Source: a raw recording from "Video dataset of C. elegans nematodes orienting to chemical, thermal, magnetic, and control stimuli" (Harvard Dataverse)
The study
The authors film groups of wild-type worms on agar in chemical, thermal or magnetic gradients or fields and in control conditions, and track centroids to compare behavioural strategies.

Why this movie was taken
It is one recording of many, experiment 4 of the magnetic condition, and was not chosen for what it shows. Nominally 20-30 N2 day-1 adults were placed together in a droplet at the centre of a 10 cm agar square; they can crawl away only once it is absorbed, at an unrecorded time. Coils apply a 0.65 gauss field; its onset and direction in the image are unknown. No fluorescent marker: worms are small bright curves in greyscale, merge when clumped and may leave or re-enter the view. Only the central ~36 mm is seen (about 56 µm/pixel, inferred). 360 frames, 5 s apart, about 30 min (inferred; no timestamps). Undulations are not resolved. Background subtraction dims static objects, including worms that barely move, and leaves dark halos around clumps. Fixed dark marks and lines are taken as plate features, reflections or pen marks of unknown meaning.

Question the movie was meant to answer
How do worms released at the centre move and distribute over time in an Earth-strength magnetic field, and is there any directional preference?

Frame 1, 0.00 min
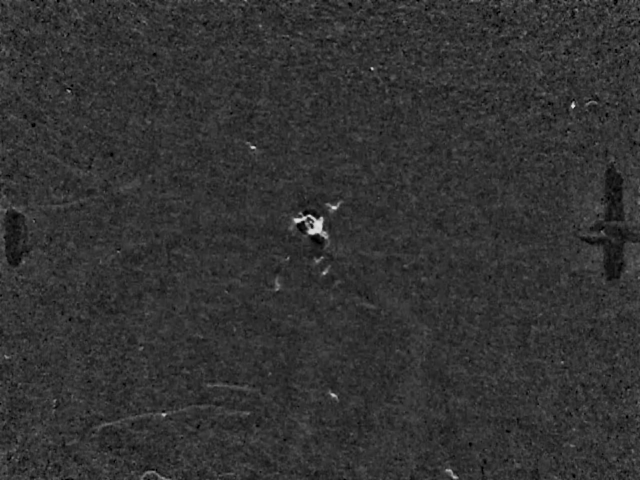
The system is a group of adult *C. elegans*, each about 1 mm long, crawling on agar without a known chemical or thermal cue. A worm moves by alternately contracting dorsal and ventral body-wall muscle, driven by motor neurons, so that bends travel along the body and push against the surface film. In other work, worms off food mix forward runs with reversals and sharp omega turns, first searching locally and then dispersing as turning declines. Sensory neurons can bias this search by changing turn frequency or by gradual steering. One study reported magnetic orientation requiring the AFD sensory neurons, but others have failed to reproduce it. The experiment asks whether an Earth-strength field biases dispersal.

Most of the group is still gathered at the release point, where bodies overlap in a clump roughly 2 mm across, too tangled to count. Residual liquid may still be holding them there by surface tension, though the film cannot be seen. Several worms lie separately within a few millimetres, one of them sharply bent, and a few worm-like signals lie farther out, so release has probably already begun. The nearby worms lie mostly on one side of the clump, but they are too few, and the field direction too uncertain, to indicate a preference.

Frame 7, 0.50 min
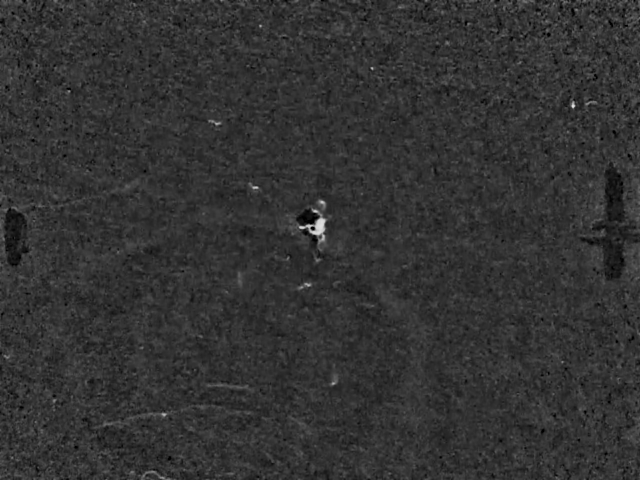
The worms are free to leave the release point, as the first note suspected. One stretches out of the clump, pulls clear after about 20 s and crawls away nearly 2 mm farther by the end of the interval. Ahead of it, another worm keeps a fairly straight run of roughly 2.5 mm, as expected from sustained forward body waves.

Other worms are still searching locally. Two outlying worms move outward, then shorten into compact shapes and head back along new courses, which fits reversals or omega turns, though the body waves are too coarse to tell which. The worm beside the clump shifts back against it and curls, perhaps from contact or residual liquid, and one near the edge has left view. The dark area in the clump grows, but background subtraction prevents reading this as departures.

The two straight runs head the same way, but this is too few worms to show a field preference. Some distant marks have not moved and may not be active worms.

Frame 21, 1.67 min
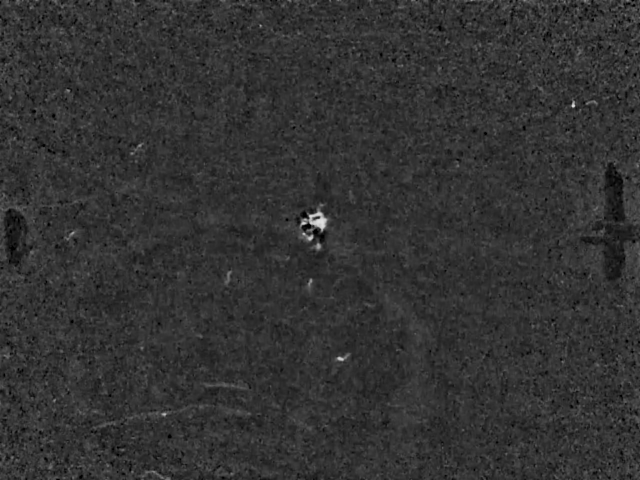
The free worms are now showing two modes of search. The pair already running outward keep going: the faster covers about 10 mm in 70 s (roughly 0.15 mm/s, typical of forward crawling off food), overtaking the other, which manages about 5 mm. Both paths curve gently the same way, without visible reversals. This could reflect steering, biased dorsal-ventral bending or a local plate cue, so their shared heading is not evidence of magnetic orientation.

Three worms below the release point stay local. One advances, compacts, re-extends and returns almost to its starting place; another shortens for about 10 s and barely relocates; the third loops and doubles back. Reversals and omega turns probably cancel their progress.

Bodies in the clump keep rearranging. One worm appears beside it and is soon no longer separate, while another stretches out and then draws back, consistent with residual liquid or contact hindering escape. A faint shape nearby at the end may be a new leaver. Several distant marks remain fixed, making active worms there unlikely.

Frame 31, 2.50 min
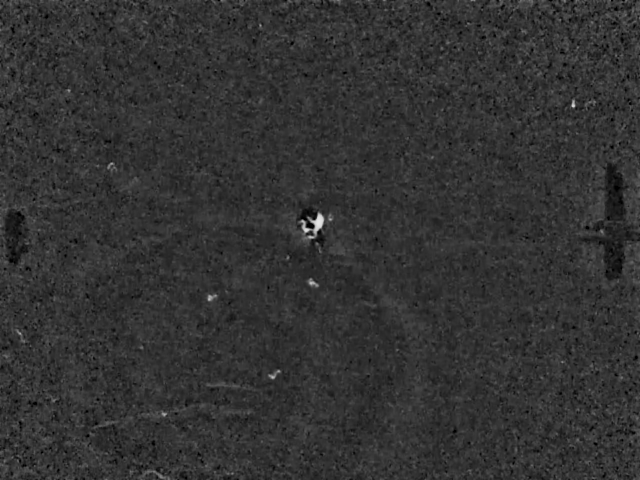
Runs and reorientations now alternate within single worms, so the two search modes in the last note are phases that each worm switches between, not fixed types. The slower outward worm advances about 2 mm, then slides back roughly half a millimetre and bends into an arch. This fits a reversal followed by an omega turn, in which command interneurons switch crawling from forward to backward before a deep bend resets the heading. The lowest worm goes the other way: it covers nearly 3 mm in 30 s, backs up by about a body length, then breaks into a fast run of nearly 2 mm in 10 s.

Another worm lunges out, retreats, compacts and leaves on a new course, while the one just below the clump only pivots. The fast runner apparently keeps curving, though it is lost briefly near the edge mark. A worm extends from the clump and ends as a small separate curl; the earlier faint shape there yielded no clear leaver. Such frequent turning makes these few headings weak evidence for a field preference.

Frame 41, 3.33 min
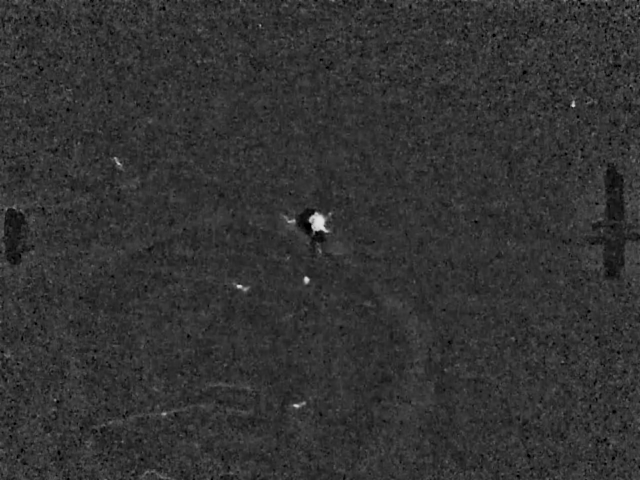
Reorientation now outweighs dispersal: most free worms switch between forward and backward crawling and undo much of their own progress. The worm to the side of and below the clump advances about 1.2 mm in 15 s, slides back nearly as far, compacts, then sets out again on almost the same heading. This looks more like a reversal followed by a shallow turn than a full omega. The formerly outward worm now creeps about 1 mm inward, then backs away again. The lowest worm runs about 2.7 mm, then turns or backs up by roughly 0.7 mm, while the worm just below the clump balls up and barely relocates. The fast runner has probably crawled out of view.

In the clump, bodies draw from an open tangle into a compact mass, possibly through mutual contact and shrinking liquid. One worm stretches out on the opposite side and ends apparently separate, while the earlier small curl is back against the group, so escape remains reversible. Headings share no common direction.

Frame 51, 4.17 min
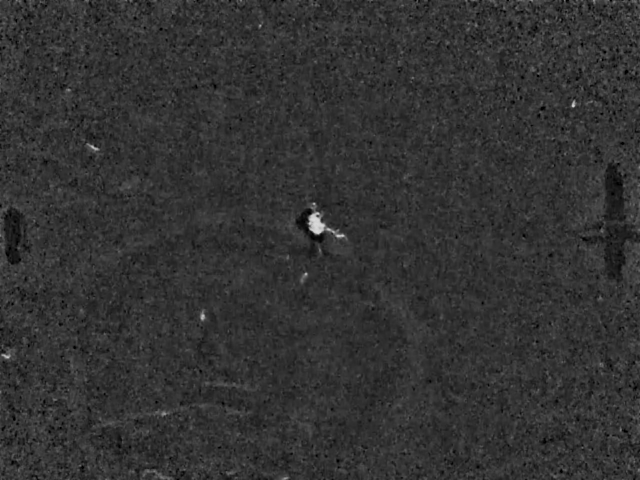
Dispersal now regains ground as several worms leave local search for forward runs. The outward worm stays within a body length for about 25 s, then advances some 1.6 mm on an outward course. The lowest worm first moves sideways, turns sharply and runs between 4 and 5 mm along a bending path to the edge of view. The worm to the side of and below the clump covers nearly 4 mm in 40 s, then shortens and comes back about 1 mm, fitting a reversal or turn. The worm below the clump uncurls, edges about 0.8 mm toward the group and returns, so relaxing the bend did not by itself bring a lasting run.

At the clump, the worm that seemed to have separated is no longer distinct and has probably rejoined, while a body chain, perhaps two worms, stretches about 1.4 mm out from the other side, still attached. A worm-like signal at the edge may be the fast runner returning. The runs diverge, giving no sign of a shared field-guided heading.

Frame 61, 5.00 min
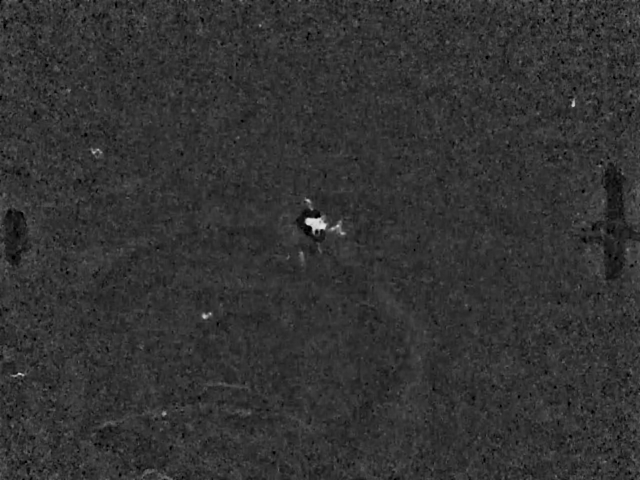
Reorientation again cancels much of the dispersal, so the surge of runs in the last note was brief. The outward worm creeps about 1 mm inward over 40 s, then goes back some 0.6 mm within 10 s, probably a reversal after slow forward crawling. The worm to the side of and below the clump repeatedly bends and re-extends within roughly a body length. The one just below the clump pivots for about 35 s, then runs about 1.3 mm back toward the group, so it can still make a sustained run. The lowest worm leaves view; an edge worm enters, retreats and is lost, and one, possibly the same, reappears nearby.

At the clump, the chain pulls free, curves alongside, then swings back into contact; its forked shape suggests two worms. It ends beside the group, barely connected if at all, while another body newly stretches out from the top. Contact or residual liquid may be drawing leavers back. Headings still share no direction.

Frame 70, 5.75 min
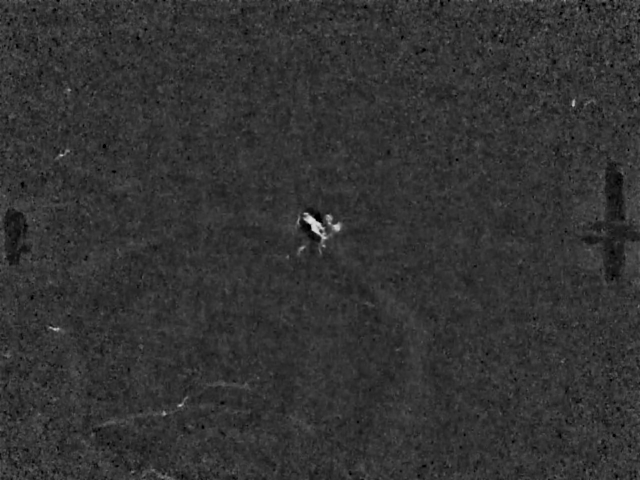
Dispersal picks up again as local search gives way to sustained forward crawling. The worm to the side of and below the clump keeps bending in place for about 10 s, then runs some 5 mm outward in 35 s, about 0.14 mm/s, typical of forward crawling off food. The deep bends probably reset its heading before forward command interneurons took over. The outward worm creeps for 20-30 s, then moves outward, netting nearly 2 mm. The worm at the edge comes in nearly 3 mm, arcs round and heads back out without visibly stopping, which fits a curving run or shallow turn better than an omega.

Escape from the clump stays reversible. The body at the top pulls clear, shortens, then is no longer separate; a thin body now along that flank may be the same worm. The forked pair curls up beside the group, and the worm just below bends and edges closer, perhaps through contact or liquid. Two of the three free runs end roughly toward one side, too few to suggest magnetic guidance.

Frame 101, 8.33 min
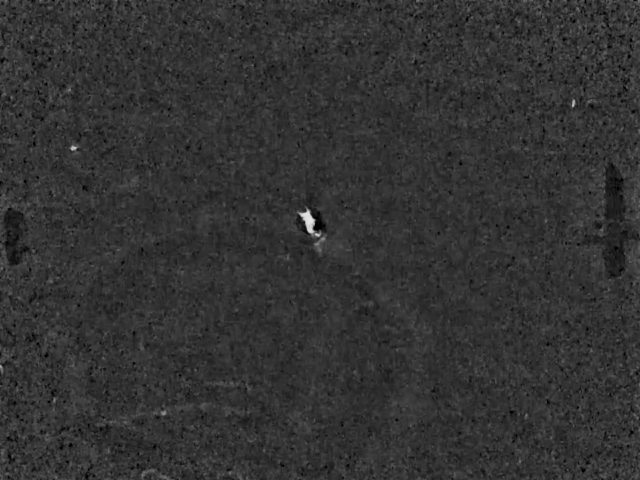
Net dispersal from the release point stalls while the worms already out keep leaving the field. The worm to the side of and below the clump extends its run, about 3 mm in 25 s and nearly 2 mm in the next, then crawls on to the edge of view by about 6.9 min and is gone. The worm that had just arced round near another edge turns inward again within seconds, comes in about 2.5 mm, curves back out in the same sense, shifts along the edge for about a minute and is lost. It keeps circling rather than holding a course, as a lasting dorsal-ventral bending bias would produce. The outward worm does the opposite: it stays short and in place for well over a minute, then edges some 0.6 mm inward. It may be pausing or repeatedly reversing and bending.

The clump draws into a compact mass. The forked pair loosens and is no longer separate; no runner appears in the open agar, so it probably rejoined. Bodies extend below, reach about 2 mm from the clump, then fold back beside it. Contact or remaining liquid could hold them; mutual attraction is not shown. Most departures so far favour one side, but with so few worms and an unknown field direction, this does not show magnetic orientation.

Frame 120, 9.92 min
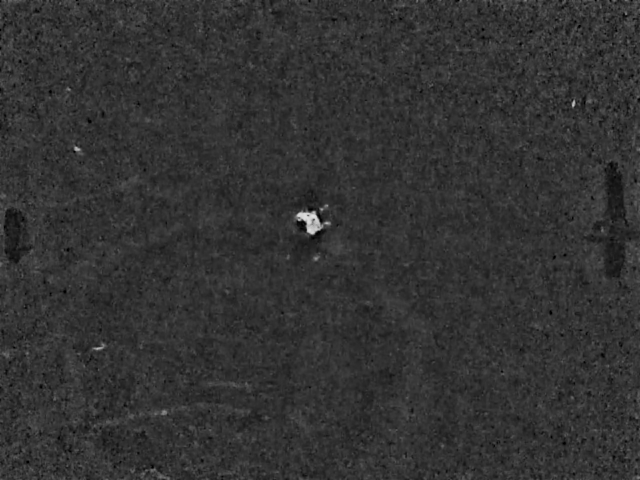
Dispersal reverses for one worm: it enters over the edge and crawls about 4.5 mm inward in 50 s (roughly 0.09 mm/s). It then changes course and loses about 1.7 mm, moving mostly sideways and partly outward, before heading inward again for about 2 mm over 30 s. That sequence fits a run interrupted by a reversal or sharp turn. It may be the worm lost at this edge earlier, so crossing the edge need not mean lasting departure in that direction.

The outward worm is active, which weakens the idea of a simple pause. It stretches, arches and shifts back and forth by about half a millimetre, yet nets almost no displacement, probably through repeated switching between forward and backward crawling.

The clump loosens from a compact mass into one with gaps, and thin bodies reach out on one flank without a clear escape. A small signal just below it, at times ring-like, may be a curled worm that hardly relocates. Nothing here indicates a field-guided heading.

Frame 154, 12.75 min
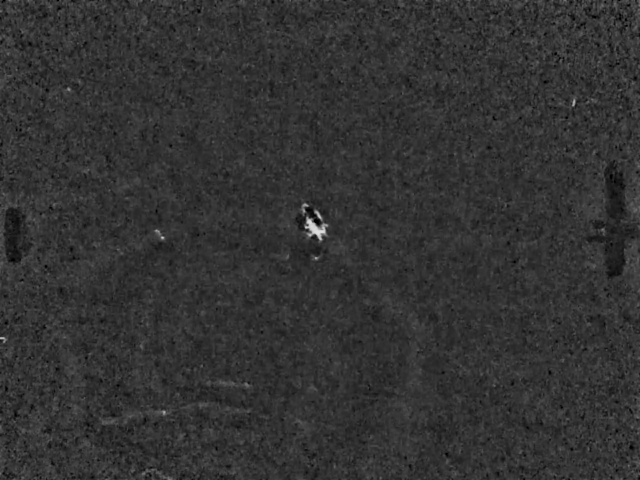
The two free worms head in opposite directions. The long-stalled outward worm first turns and moves sideways, netting about 2.6 mm in 85 s, then resumes forward crawling, covering 6 mm in the next 85 s and ending about 5 mm closer to the group than it began. Its pace rises from about 0.055 to 0.07 mm/s and its path straightens, probably as reversals and turns give way to sustained forward drive. This inward run could be chance reorientation or attraction.

The worm that had entered over the edge first crosses the agar at up to about 0.1 mm/s, curves outward, then runs alongside the edge, doubles back and turns again before reaching the limit of view, fitting repeated reversals or sharp turns. These opposing courses argue against a shared field-guided heading here.

Bodies stretch below the clump, draw back, then spread into an open tangle about 2.5 mm long (some gaps may be subtraction artefacts), with no escape visible. The small signal below stays put for nearly 3 min. Because it was absent before about 8.7 min and appeared where bodies had been stretching, a curled, almost motionless worm still explains it better than a plate feature.

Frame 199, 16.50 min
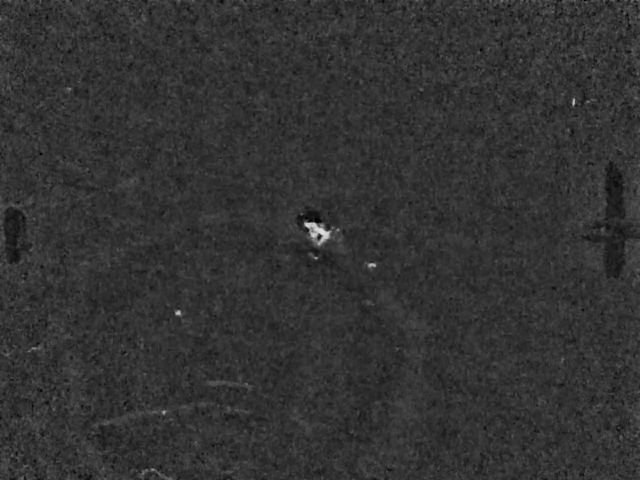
Escape from the clump resumes, with at least one worm clearly free. Bodies first stretch below it and along one flank; by about 14.7 min worms lie on opposite sides. The one on the lower flank then passes beneath the clump and by 15.25 min is alone in open agar, some 4 mm away, having covered about 4.5 mm in 30 s (0.15 mm/s), a full-speed forward run. It crosses to about the same distance farther round, swings back toward the group, and after further turning ends compact, roughly 3.5 mm out, probably through reversals or sharp turns. Another body beside the clump is lost by the end and has probably rejoined, so release is slow and reversible, perhaps held by contact or residual liquid.

The long-stalled outward worm's inward run ends: it covers about 2.7 mm in 35 s, then lingers, doubles back and drifts across the agar. It ends no nearer the group, which weakens the attraction idea. A worm at the edge enters, retreats and may reappear. The small signal below the clump keeps its place but opens into a shallow V, as a bent worm that hardly moves would. Headings remain mixed, with no sign of field guidance.

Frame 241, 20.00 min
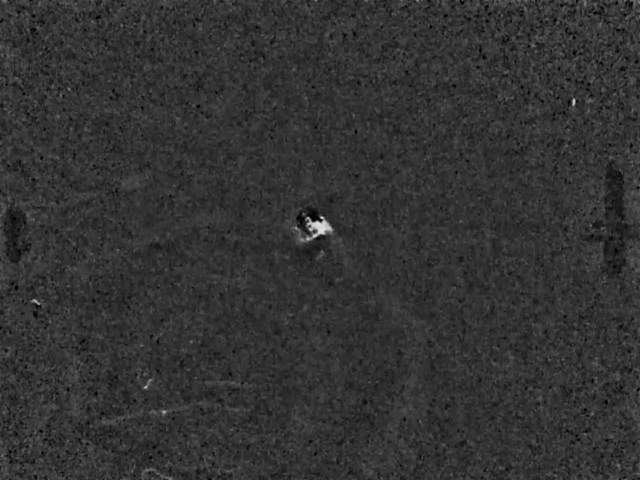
Leaving and rejoining now happen together, and long runs sit beside tight circling. One worm comes off the clump's flank at about 16.6 min just as the recent escapee turns back. The escapee most likely rejoins by about 17.2 min, while the new leaver covers some 10 mm in a minute (0.17 mm/s) round one arc, ends more than 10 mm from the clump and probably leaves view. The two pass within 2 mm, so a swap is not fully excluded.

The worm that had been drifting leaves its local search. It covers about 15 mm at 0.08-0.09 mm/s, heading away from the group, then across the agar, then partly back along one wide arc. A worm near the edge instead circles: it goes round one smooth loop about 4 mm across and a second of about 2 mm, always turning the same way and without visible stops. A steady dorsal-ventral bias in bending would produce both curves without omega turns. The two turn in opposite senses, perhaps because they lie on opposite sides. No fixed heading is held.

The rest keep rearranging, still held together. The signal below the clump curls, straightens into a worm-length rod, then fades, as a barely moving worm would under background subtraction.

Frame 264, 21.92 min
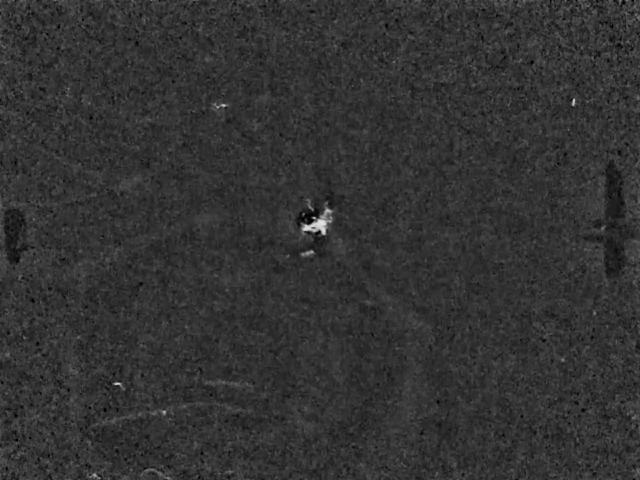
Escape from the clump resumes, and this leaver goes straight into sustained forward crawling. A faint worm is about 3 mm above the clump by 21.0 min, almost certainly a departure from it. It then covers about 6 mm in 55 s and ends nearly 9 mm out. At 0.09-0.12 mm/s with no visible reversal, forward drive probably dominates, while its gradual turn to one side suggests a slight dorsal-ventral bending bias or shallow steering. The rest first stay compact, then stretch thin bodies from the upper flank, still attached.

The barely moving worm below the clump brightens, reorients and shifts roughly half a millimetre, strengthening the view that it is a live animal flexing without crawling away.

Farther out, two worms meet. The one that had run the wide arc moves nearly 4 mm farther away while another enters over the lower edge, and around 21.0 min their bodies overlap. One then crawls about 4 mm back inward in under a minute; the other returns to the edge. They could have exchanged courses at the overlap, so touch may or may not have turned either of them. One escape on a curving path gives no evidence of field guidance.

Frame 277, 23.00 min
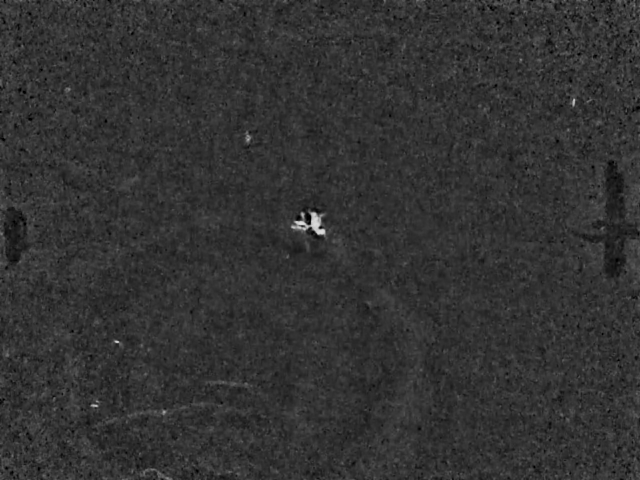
Curved paths now bring dispersing worms back on themselves. The recent escapee adds about 1.4 mm to its outward trip in 10 s, then turns back and covers some 4 mm toward the release point in 45 s (about 0.08 mm/s), ending about 6.5 mm from the clump after a slight setback. A long reversal or sharp turn could explain this; attraction is not shown.

Farther out, a worm runs about 8.5 mm in 65 s (0.13 mm/s) around a smooth arc, ending only 2-2.5 mm from its start. A sustained dorsal-ventral bending bias probably drives the loop. A second worm, probably the one last seen at the lower edge, crawls inward.

The worm below the clump swings from crosswise to nearly lengthwise and edges about half a millimetre closer, further evidence that it is alive. Clumped bodies loosen and two extend side by side from one flank, with no clear escape. Such loops and returns argue against a fixed field-guided heading.

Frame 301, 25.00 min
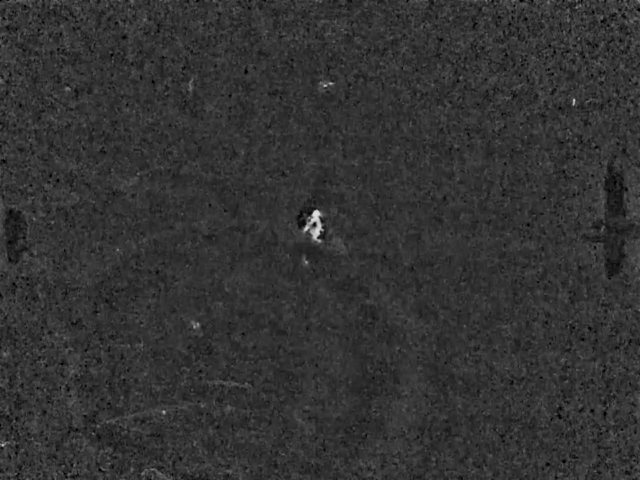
Dispersal gains ground as another worm leaves the clump. It first reaches out from the upper flank, is about 3 mm clear by 23.67 min, then adds some 5 mm in 80 s (about 0.07 mm/s), fitting steady forward crawling before it ends compact, turning crosswise. The earlier escapee abandons its inward course, which further weakens the attraction idea: it moves across and outward, slips back about 0.6 mm, probably reversing, then speeds round an arc to end roughly 10 mm out.

The two distant worms come within about 1 mm of each other, then separate. Steady paths near 0.1 mm/s suggest they passed without pausing, though they could have swapped back. One crawls inward, then stalls and shortens; the other lingers for 40 s before running to the edge.

The clump draws in its side-by-side bodies. The worm below it closes on the group and is no longer distinct by about 24 min. At 25.0 min a worm again lies clear there, about 2 mm from the centre, either the same animal coming back out or a new leaver. Headings still diverge, giving no sign of field guidance.

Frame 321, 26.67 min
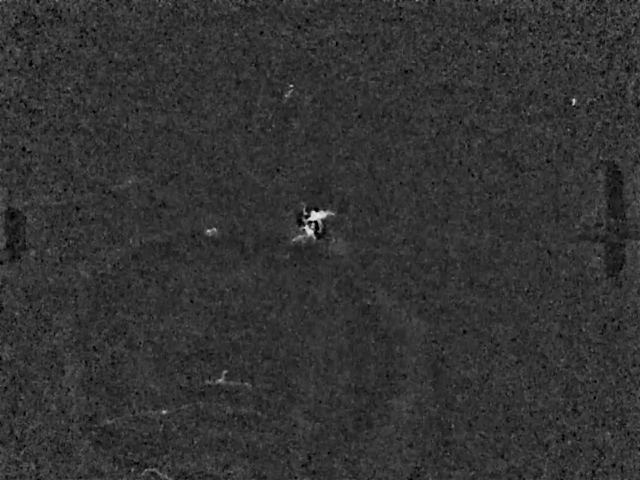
Forward drive dominates in the earlier escapee. It covers about 13-14 mm in 100 s (0.13-0.14 mm/s), first passing beside the clump roughly 10 mm out, then turning inward to end about 6 mm away. Its pace hardly drops, so a growing dorsal-ventral bending bias fits, although its compact shape before the tightest part leaves a sharp turn possible. Its heading swings through roughly 160°, which argues against a fixed magnetic course.

The newer leaver crawls sideways about 4 mm in 65 s, then retraces nearly 2 mm, probably after a reversal or sharp turn. The stalled distant worm edges 2 mm inward, reorients, and runs outward to about 3 mm beyond its start.

The worm that has just come out below the clump slides back about 0.7 mm toward it and is no longer separate by 25.5 min. It has probably rejoined, so this exit too was brief. The compact clump later opens, with bodies stretching from several sides but none clearly escaping.

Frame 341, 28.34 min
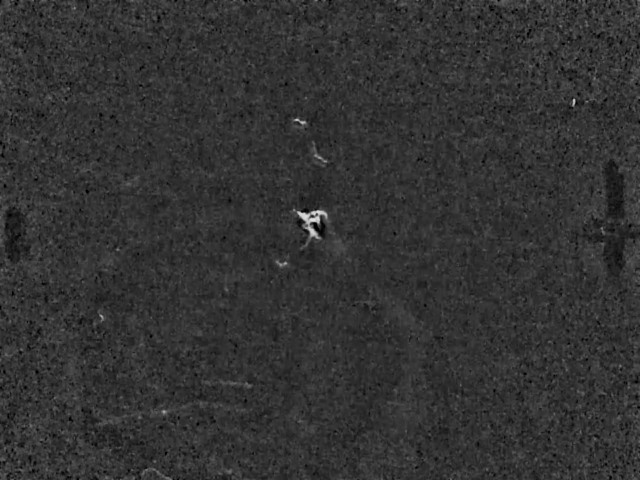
Escape from the clump quickens, with three leavers in this interval. The first stands just above the group by 26.92 min, then crawls some 8 mm in 85 s (about 0.1 mm/s) around one flank and ends below it, staying roughly 3 mm out. A sustained dorsal-ventral bending bias would drive such an orbit without outward progress. Two more stretch from the upper flank by about 27.75 min and are both free by 28.0 min, one trailing the other by about a body length; roughly 4 mm out they overlap and end as one long shape.

The earlier escapee runs nearly 8 mm in 50 s, passes below the clump, slows about 2 mm from it and is lost, so it may have rejoined; one approach does not show attraction. The previous leaver crawls inward some 2.4 mm, then shuttles within about 1 mm, probably reversing repeatedly.

The distant worm covers about 11 mm in 100 s, swinging through more than 90° on a smooth arc. These curved, diverging paths again show no fixed magnetic course.

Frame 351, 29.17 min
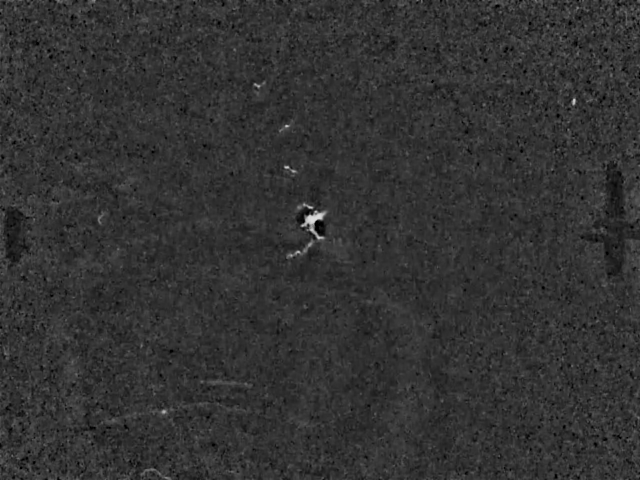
Forward crawling and local turning run side by side in the animals above the clump. Three worms now lie there, as the two overlapping leavers part. One of them runs on, reaches the earlier shuttling worm and briefly overlaps it; then a single worm runs outward at about 0.09 mm/s while the other barely relocates. Identities could have swapped, so contact need not have triggered the run. The second leaver drifts some 2 mm sideways and slightly inward.

The orbiting worm continues about 2 mm beneath the clump, shortens, then heads back, probably through a reversal or sharp turn. It ends in a chain almost touching a body reaching from the group. Another body reaches from one flank and draws back.

The distant worm crawls nearly straight for 5.5 mm (0.11 mm/s), so its earlier bending bias has relaxed. One straight run does not show magnetic guidance.

